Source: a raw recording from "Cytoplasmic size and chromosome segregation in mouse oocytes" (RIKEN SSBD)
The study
The authors artificially halve or double the cytoplasm of mouse oocytes, film controls alongside, and ask how cytoplasmic volume relates to the spindle, which forms without centrosomes, and to chromosome segregation in meiosis I.

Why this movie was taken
It is one of many time-lapse recordings made to compare oocytes of different cytoplasmic size. Whether this oocyte is halved, doubled or a control was not recorded, nor was its stage at the first frame. Left panel: confocal fluorescence, a maximum projection of 11 planes 4 µm apart, so depth is lost. Green (EGFP) is probably spindle microtubules and magenta (mCherry) probably chromosomes; both are inferred, as the archive names no markers. Right panel: transmitted light, middle plane only. 0.119 µm per pixel, field 53 µm; 200 frames about 5.03 min apart, 0 to 1000 min. Sixteen frames are missing and appear black. Jumps of the whole field are probably the microscope re-centring. Images are smoothed, gamma 0.8, with fixed contrast per channel; bleaching is uncorrected. The recording was not selected for what it shows and may be uneventful.

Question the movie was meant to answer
How do the spindle and chromosomes behave over time in this oocyte, and does that behaviour depend on cytoplasmic size?

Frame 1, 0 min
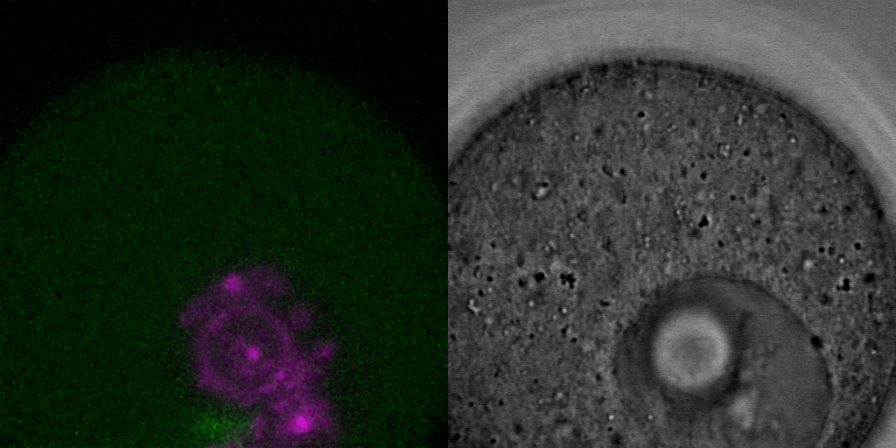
This is a mouse oocyte in late prophase I, with its large nucleus, the germinal vesicle, still intact; one frame cannot say whether it is arrested or already resuming meiosis. A smooth, granule-free nucleus about 25 µm across lies off-centre within the granular cytoplasm and holds a prominent round nucleolus. The probable chromatin marker rings the nucleolus, with bright foci that are probably clustered pericentromeric heterochromatin. This resembles the "surrounded nucleolus" state, which in other work marks transcriptionally quiet, meiotically competent oocytes [PMC10380668].

The probable microtubule marker is mostly diffuse in the cytoplasm, and no spindle exists yet. One brighter patch beside the nucleus may be a microtubule-organizing centre.

Normally, release from high cAMP lets CDK1 activate, the nuclear envelope breaks down and chromosomes condense. Without centrosomes, acentriolar organizing centres and motors gather microtubules into a ball that becomes a bipolar barrel. Bivalents align, the spindle moves to the cortex, and anaphase sends half the chromosomes into a small polar body.

The experiment asks whether cytoplasmic volume alters this sequence, since it could set the supply of spindle components and dilute nuclear factors and checkpoint signals. The visible curvature suggests a cell roughly 60 µm wide, smaller than a typical 75–80 µm oocyte. Halving is therefore plausible, but one plane and a cropped outline cannot establish it.

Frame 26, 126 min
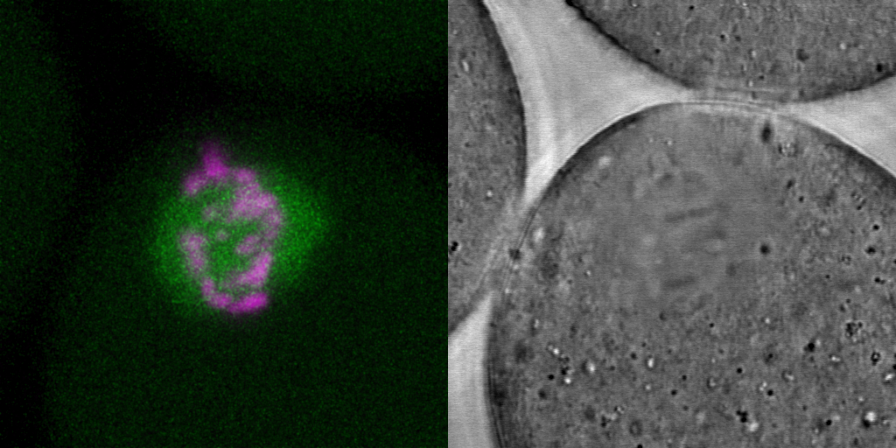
The first oocyte resumes meiosis, while a neighbour that has already lost its nucleus assembles its spindle and becomes the cell followed. In the first, the nuclear outline and nucleolus are sharp at 15 min, the outline is no longer seen at 20 min although the focal plane has shifted, and by 25 min the chromatin ring has collapsed into condensing clumps, so envelope breakdown probably falls between 15 and 25 min. The probable microtubule marker brightens beside the nucleus at 15–20 min, probably an organizing centre. The neighbour enters the field at 10 min with condensed chromosomes, and imaging centres on it; its own envelope breakdown came before it was seen, and the earlier size estimate does not apply to it.

In the neighbour, by 40 min microtubules gather among the clumped chromosomes, and by 60 min the chromosomes have separated around a rounded microtubule mass. The bivalents then elongate and collect into a belt, leaving microtubules on both sides by 106 min. At 126 min the belt looks like a tilted, partly hollow ring about 17 µm across, and the microtubule mass is broader along its axis, suggesting emerging bipolarity. Motors probably push chromosome arms outward while lateral kinetochore contacts orient bivalents, as in other mouse oocytes. One group still projects beyond the belt, so alignment is incomplete.

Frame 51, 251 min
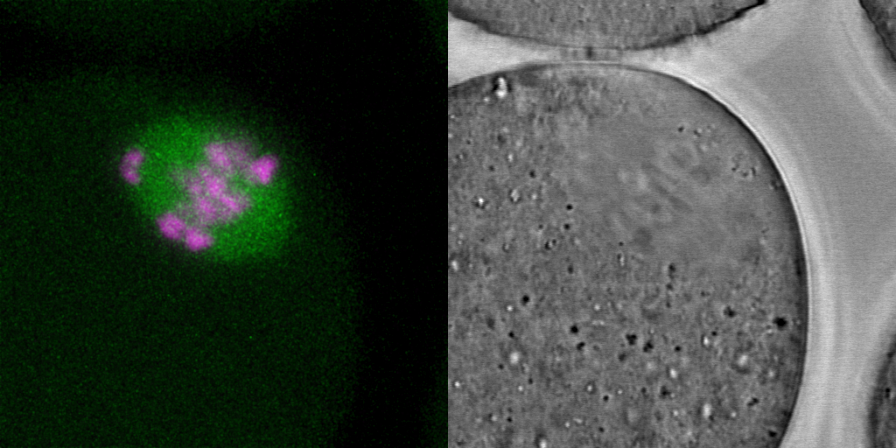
The oocyte completes a bipolar spindle but does not hold all its bivalents at the equator, so it is still in prometaphase I. By 146 min microtubules form a barrel about 23 µm long, with chromosomes banded across its middle. At 166 min many bivalents lie elongated along the spindle axis, as expected when opposing kinetochore pulls stretch them.

The band then broadens by 211–231 min; part of this may be the spindle tilting in the projection. By 251 min, however, one group, probably a single bivalent, sits at one end of the barrel, about 10 µm from the main cluster. Its attachments are probably incorrect or still being corrected; in other mouse oocytes, Aurora kinases destabilise such attachments before stable kinetochore fibres form.

The chromosomes approach the visible cortex only slightly, from about 13.5 to 11.5–12 µm away, most of it by 206 min. The spindle axis swings steadily by about 60° between 146 and 196 min, which could be the spindle turning or the whole cell rolling. Chromosome segregation has not begun.

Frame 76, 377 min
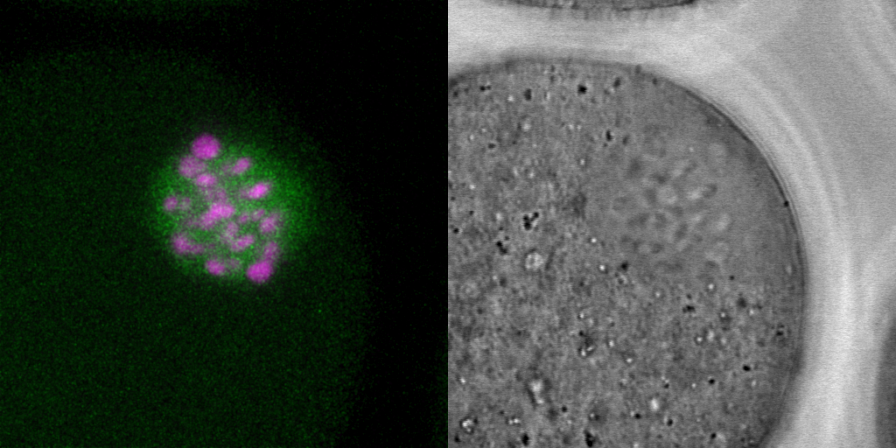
The oocyte reaches a metaphase I-like alignment and holds it without entering anaphase. By 271 min the outlying bivalent is no longer at the spindle end, so it has probably congressed, consistent with its attachments having been corrected. Through 312 min the bivalents form a compact band across the barrel, several stretched along its axis as if under opposing kinetochore pulls.

From 337 min the bivalents appear as separate bodies spread over a disc about 14–16 µm across, while the spindle outline becomes nearly round. The disc matches the earlier band's length, so the spindle has probably turned to show its plate nearly end-on, rather than its bivalents scattering. True scattering is less likely but cannot be excluded, because projection hides displacement along the new axis.

The whole oocyte may have rolled, or the spindle may have rotated within it. Its centre remains about 13 µm from the visible cortex, showing no clear migration, though movement in depth would be missed.

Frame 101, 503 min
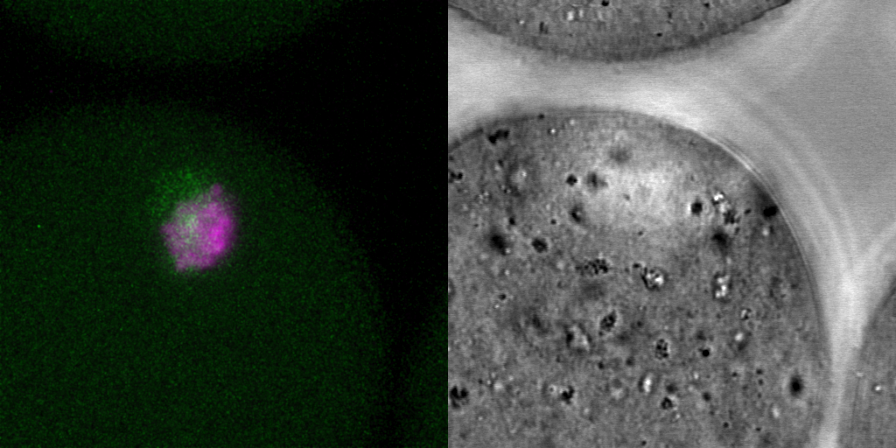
The oocyte completes meiosis I, segregating its chromosomes and extruding a polar body. At 397 min roughly 20 separate bodies, matching the mouse bivalent number, lie in one disc seen nearly end-on, and most are still whole at 412 min. At 417 min the disc abruptly resolves into about 30 or more smaller bodies, many in closely spaced pairs. This is probably anaphase onset, with homologues parting as the APC/C frees separase to cut arm cohesin. The plate has also moved to about 9.5 µm from the cortex, from about 12.5 µm before 390 min, so a late cortical approach is visible.

By 432 min two chromosome masses sit 22 µm apart across an unpinched microtubule shaft. At 437 min the shaft is pinched between oocyte and polar body, where the cytokinetic ring probably constricts, and by 442 min the masses are 32 µm apart, with no obvious laggard. The polar body is 20–25 µm across. By 482 min the bridge has narrowed to a bright midbody-like knot and the masses are 23 µm apart. A neighbouring oocyte beside it shows its own separated chromosome mass and bright microtubules from about 462 min.

At 503 min a chromosome cluster with faint microtubules remains in the oocyte; the polar body fades out of the imaged depth from 492 min, probably through rolling or refocusing, so a meiosis II spindle cannot be confirmed.

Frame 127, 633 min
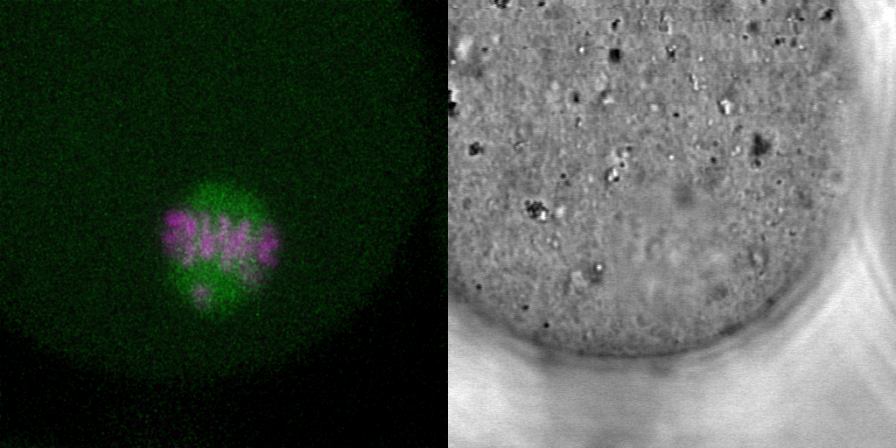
The oocyte builds its meiosis II spindle, settling the doubt at 503 min. The microtubule marker around its condensed chromosomes is weakest near 513 min, while they loosen into an open cluster; by 538 min a bright microtubule mass has grown around them, with no nucleus in between. Known work attributes this direct passage to rebounding CDK1 activity, with Mos/MAPK preventing DNA replication. The polar body passes across the oocyte as a dim, out-of-focus mass at 523–528 min and is clear beside it by 548 min, about 21 µm across, its own chromosomes amid microtubules.

The chromosomes, presumably dyads with joined sisters, span the spindle at 568 min and pack into a bent plate by 588 min. At 633 min the spindle is about 16 µm long, shorter than the 23 µm meiosis I barrel, though tilt contributes. One body, possibly a dyad or lone chromatid, lies about 6 µm off the plate, so alignment looks incomplete. The spindle points toward nearby cortex; normally it lies parallel, but rolling and projection limit that reading. Sisters have not visibly separated; metaphase II arrest, normally held by Emi2, remains to be shown.

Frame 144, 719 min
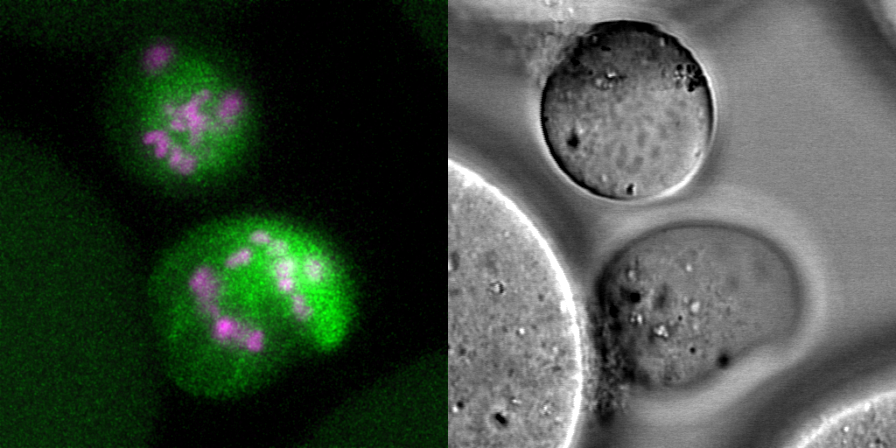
The oocyte's meiosis II spindle holds its chromosomes in an aligning band through 698 min without visible anaphase. The body off the plate at 633 min has joined the band by 648 min, consistent with congression. The band loosens at 673 min and tightens again by 688 min, through tilt or chromosome oscillation. This is the oocyte that extruded its polar body: the same cell outline and single spindle stay in view since then. The metaphase-like plate held for an hour fits metaphase II arrest, which cytostatic factor normally maintains by restraining the APC/C [PMC1794241]. The chromosomes lie about 16–18 µm from the visible cortex, unusually deep for meiosis II, which may reflect rolling and projection or a poorly anchored spindle.

By 719 min imaging has slid off that spindle onto two cells about 20–24 µm across, probably first polar bodies, lying beside larger oocytes. The upper one has been partly visible next to the followed oocyte since about 663 min, close to where its polar body lay at 548–573 min, so it is probably that polar body; the lower cell's parent is unclear. In the upper cell the microtubule marker forms a compact mass, about 13 by 10 µm, around loosely grouped chromosomes, with one about 9 µm outside; poles are not yet distinguishable. In the lower, brighter cell the chromosomes lie in an open ring and the marker concentrates along one flank. Both retain M-phase-like chromatin.

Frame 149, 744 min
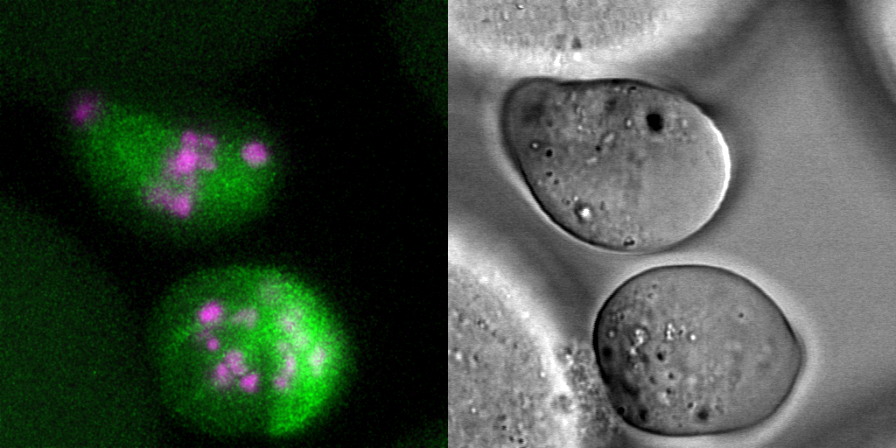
The upper small cell comes to show a spindle-like array with a metaphase-like plate, while the lower one stays disorganised. In the upper cell the microtubule marker goes from a compact mass to a curved one about 20 µm long and 8.5 µm wide at its bright core. The chromosomes gather into a crosswise band over its middle. One body lies toward the tapering end of the cell, about 14 µm from the band, up from about 9 µm, and another appears about 9 µm away on the opposite side, so both may be stranded near the spindle's ends. The cell itself elongates to about 27 µm from 729 min. Either the spindle is stretching into shape, or the cell is rolling to show an existing one from the side; no individual fibres are resolved.

The lower cell loses the notch beside its bright lobe and rounds up by 744 min, probably through cortical actomyosin remodelling rather than cytokinesis. Its chromosomes stay in an open, irregular ring. The probable microtubule marker stays concentrated along one flank, where the cytoplasm holds few granules; this could be unpolymerised, organelle-excluded tubulin as well as microtubules. Neither cell segregates chromosomes.

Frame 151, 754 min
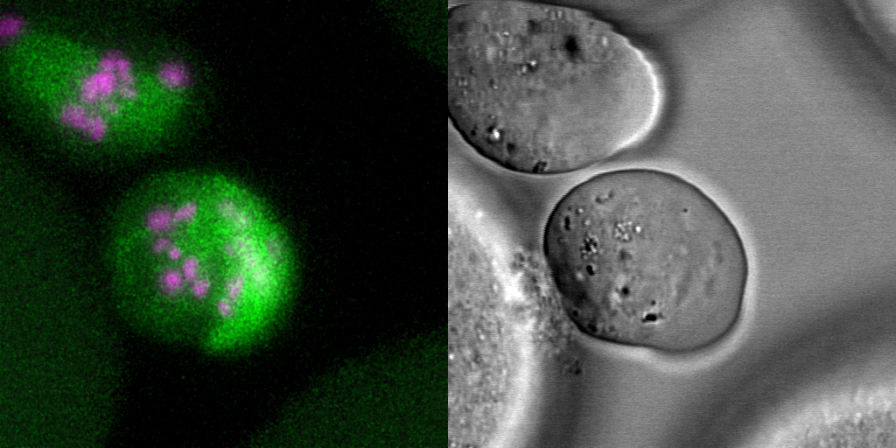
The upper small cell holds its metaphase-like spindle without segregating chromosomes in these 10 minutes, while the cortex of the lower one keeps remodelling. In the upper cell the band stays across the middle of the curved microtubule mass, and the two outlying bodies stay roughly 13–14 and 8–9 µm from it. Their separation has stalled, so the array is neither bringing them back to the plate nor carrying them further, as if they are stranded near its ends.

In the lower cell a shallow indentation returns beside its marker-rich flank by 754 min, so the rounding I noted at 744 min was temporary. It does not deepen into a furrow, which favours fluctuating actomyosin tension over cytokinesis.

The lower cell's chromosomes form a loose ring whose two sides, about 8 µm apart, look like irregular rows, one within the marker-rich flank. This looks superficially like anaphase, but the gap has not widened since 744 min and no bipolar microtubule array joins the rows. The flank's sharp edge meets the indentation, so it may be a partly separate lobe, or another compartment overlapping in projection.

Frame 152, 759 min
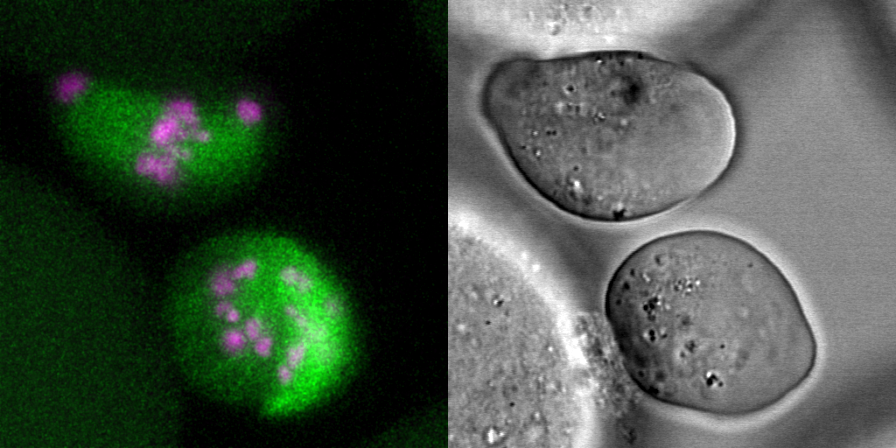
The upper small cell keeps its metaphase-like spindle over these 5 minutes, and neither cell moves toward segregation. In the lower cell, the two sides of the loose chromosome ring remain about 8 µm apart and individual bodies keep nearly the same arrangement, arguing further against an anaphase in progress. Its indentation has largely smoothed out while the marker-rich side becomes more angular. Cortical tension is probably shifting around the cell without organising a cleavage furrow.

The upper cell is now fully in view, tapered and about 30 µm long, with one side flattened beside a granular neighbour. Its chromosome band crosses a curved microtubule mass about 21 by 8 µm, narrower than the cell and edged about as sharply as the oocytes' own spindles, which favours polymerised microtubules over free tubulin. One outlying body lies in the narrow tip, about 13 µm from the band, and the opposite body roughly 10 µm away, each toward one end of the array. They are probably chromosomes that failed to align, though cell deformation or rolling may add to the small shift since 754 min. The condensed chromosomes still suggest M phase; individual fibres are too faint to resolve.

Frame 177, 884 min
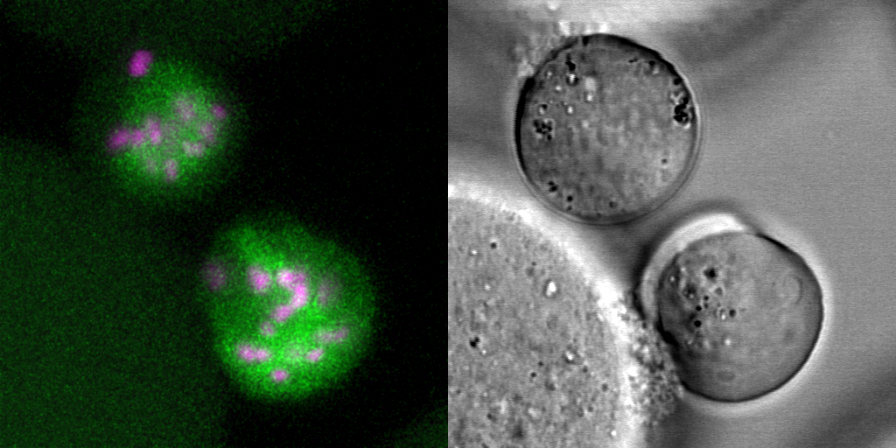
The upper small cell keeps its spindle-like array but probably turns it toward end-on, while the lower cell's chromosomes rearrange without aligning. The upper cell holds its plate across a mass about 20 by 8 µm until about 840 min. By 869–884 min the mass appears only about 13 µm long, the chromosomes spread from a band into separate bodies, and the cell goes from about 30 µm long to a nearly round 22 µm. Granules shift across the cell at the same time, as expected if it is rolling. The followed oocyte's plate opened in the same way at 337 min. True shortening of the array and loosening of the plate remain possible. One outlying body merges with the main group in projection and the other lies about 9–10 µm away, which the same foreshortening would produce.

In the lower cell, the two rows give way to a curved, irregular arrangement, further evidence against anaphase. The marker becomes less confined to one flank, weakening my separate-lobe suggestion. Its side facing granular material by the oocyte indents from 799 to 864 min, and by 884 min a pale crescent borders the cell, possibly a bleb or an out-of-focus lobe rather than cytokinesis.

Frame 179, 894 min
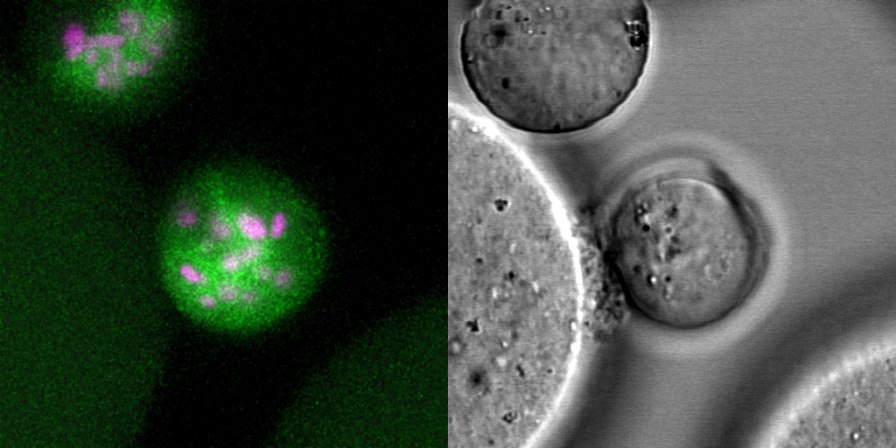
The upper small cell's spindle-like mass still looks foreshortened, and the lower cell mainly rounds up and turns over these 10 minutes. The lower cell's fluorescent outline loses the angular shoulder but stays about 20 µm across. Its in-focus transmitted-light section shrinks to about 18 µm inside a blurred rim, as expected if the cell shifted or rolled in depth. This favours an out-of-focus lobe over an active bleb for the crescent I noted at 884 min.

The lower cell's chromosomes remain scattered through much of the cytoplasm. The curved group breaks into separate bodies, but several brighten or fade together, so rolling probably explains much of the rearrangement. The probable microtubule marker is somewhat stronger among the chromosomes, perhaps reflecting weak local assembly, yet no poles or plate appear.

The upper cell stays round at about 22 µm. Its chromosomes lie over a microtubule mass about 14 by 8 µm at 889 min, spread like a tilted plate rather than lost from the array. Its outlying body is beyond the field at 894 min, so its fate is unknown.

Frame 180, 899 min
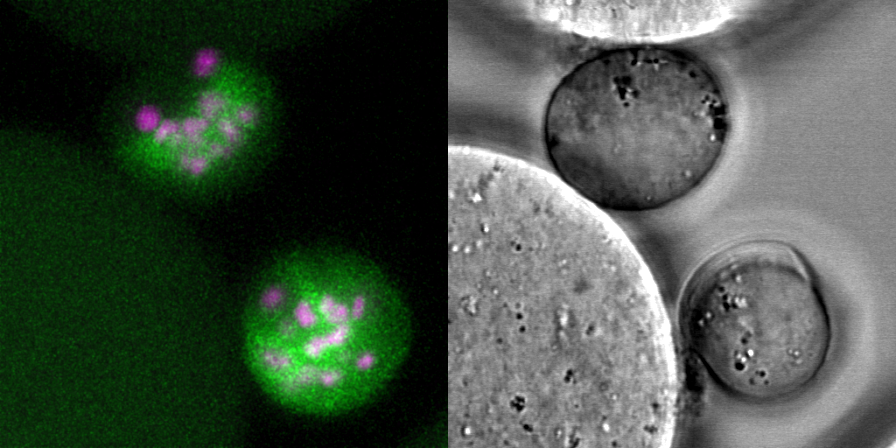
The upper small cell's spindle-like array appears longer again, while the lower cell's chromosomes largely hold their places over these 5 minutes. Nearly every body in the lower cell can be matched to its earlier position relative to the others. Some on one side fade while central ones brighten, so a slight tilt or shift in depth explains more than chromosome transport. Two neighbouring central bodies now look joined in a rod about 5 µm long, probably through overlap rather than alignment. The marker there forms no poles.

The lower cell's pale crescent now has a sharp outer edge and almost no granules, so a real lobe or bleb is again plausible, seen closer to focus; it shows no constricting furrow.

The upper cell, still about 22 µm long, carries its chromosomes on a curved microtubule mass about 15 by 7 µm, consistent with the array rolling back toward a side view. It retains the outlying chromosome body lost from view at 894 min, near the cortex and roughly 8 µm from the main group, with a second body at the group's edge. Both sit where the marker is weak, as expected if few microtubules reach them.

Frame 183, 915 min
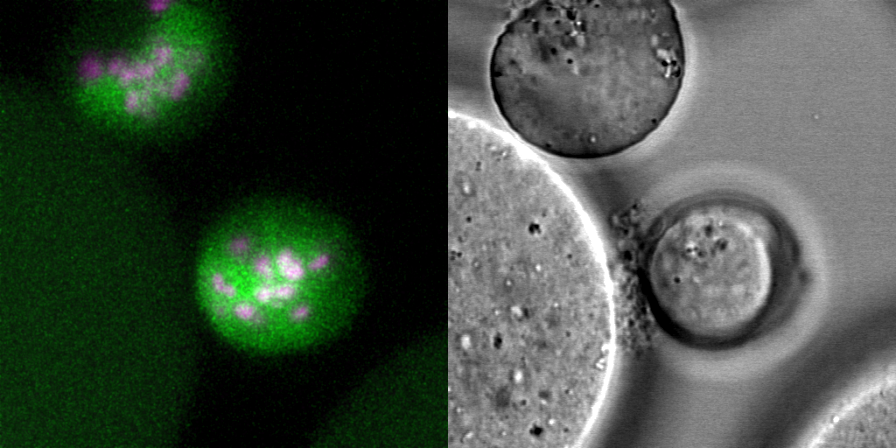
The upper small cell keeps its curved spindle-like array without separating chromosomes over these 16 minutes, and the lower cell's changes look like a turn or shift in depth. Most of the lower cell's chromosomes keep their relative order. The central rod I noted at 899 min tilts by roughly 20° and now resolves better into two adjacent bodies, favouring chance overlap. Other bodies dim and brighten as they change depth. The probable microtubule marker is strongest among the chromosomes on the side facing the oocyte, perhaps reflecting local assembly, but no poles form.

The lower cell's sharp transmitted-light section shrinks to about 14 µm, while the marker still fills a 20 µm outline, so the cell has probably moved relative to the focal plane rather than shrunk. The sharp crescent seen through 905 min becomes a broad blurred rim, which weakens my case for a real lobe.

In the upper cell, the microtubule mass is about 16 by 7 µm with the chromosomes along its middle, and the outlying cortical body remains about 8 µm from the main group, showing no recapture.

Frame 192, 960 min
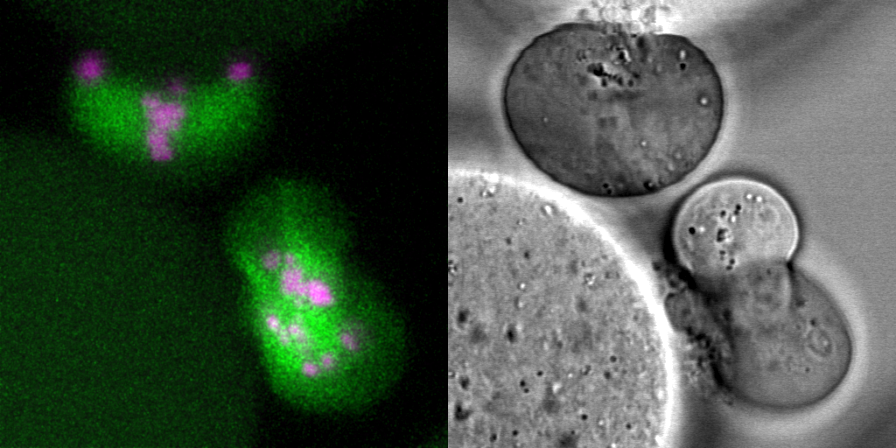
The upper small cell again shows its plate edge-on: most chromosomes form a compact band about 9 µm long across a curved microtubule mass, with one outlying body toward each end of the cell. Between 930 and 960 min the mass appears to lengthen from about 17 to 21 µm, the outliers go from about 12.5 to 18 µm apart and the cell outline reaches about 26 µm. The same layout appeared at 744–839 min, so the cell has probably rolled a persistent spindle back to a side view, although new congression is possible. Two chromosomes stranded near the poles of a bipolar spindle fit best, though no fibres are resolved.

The lower cell turns its two lobes side by side, a granular one about 14 µm wide and a larger, smoother one, with a notch between them. The 14 µm section at 915 min was therefore probably the smaller lobe, and the crescent a real second lobe. Most chromosomes lie in the larger lobe or near the junction, unaligned. No progressive furrowing is visible, so this is probably not cytokinesis; whether the lobes share cytoplasm is unclear.

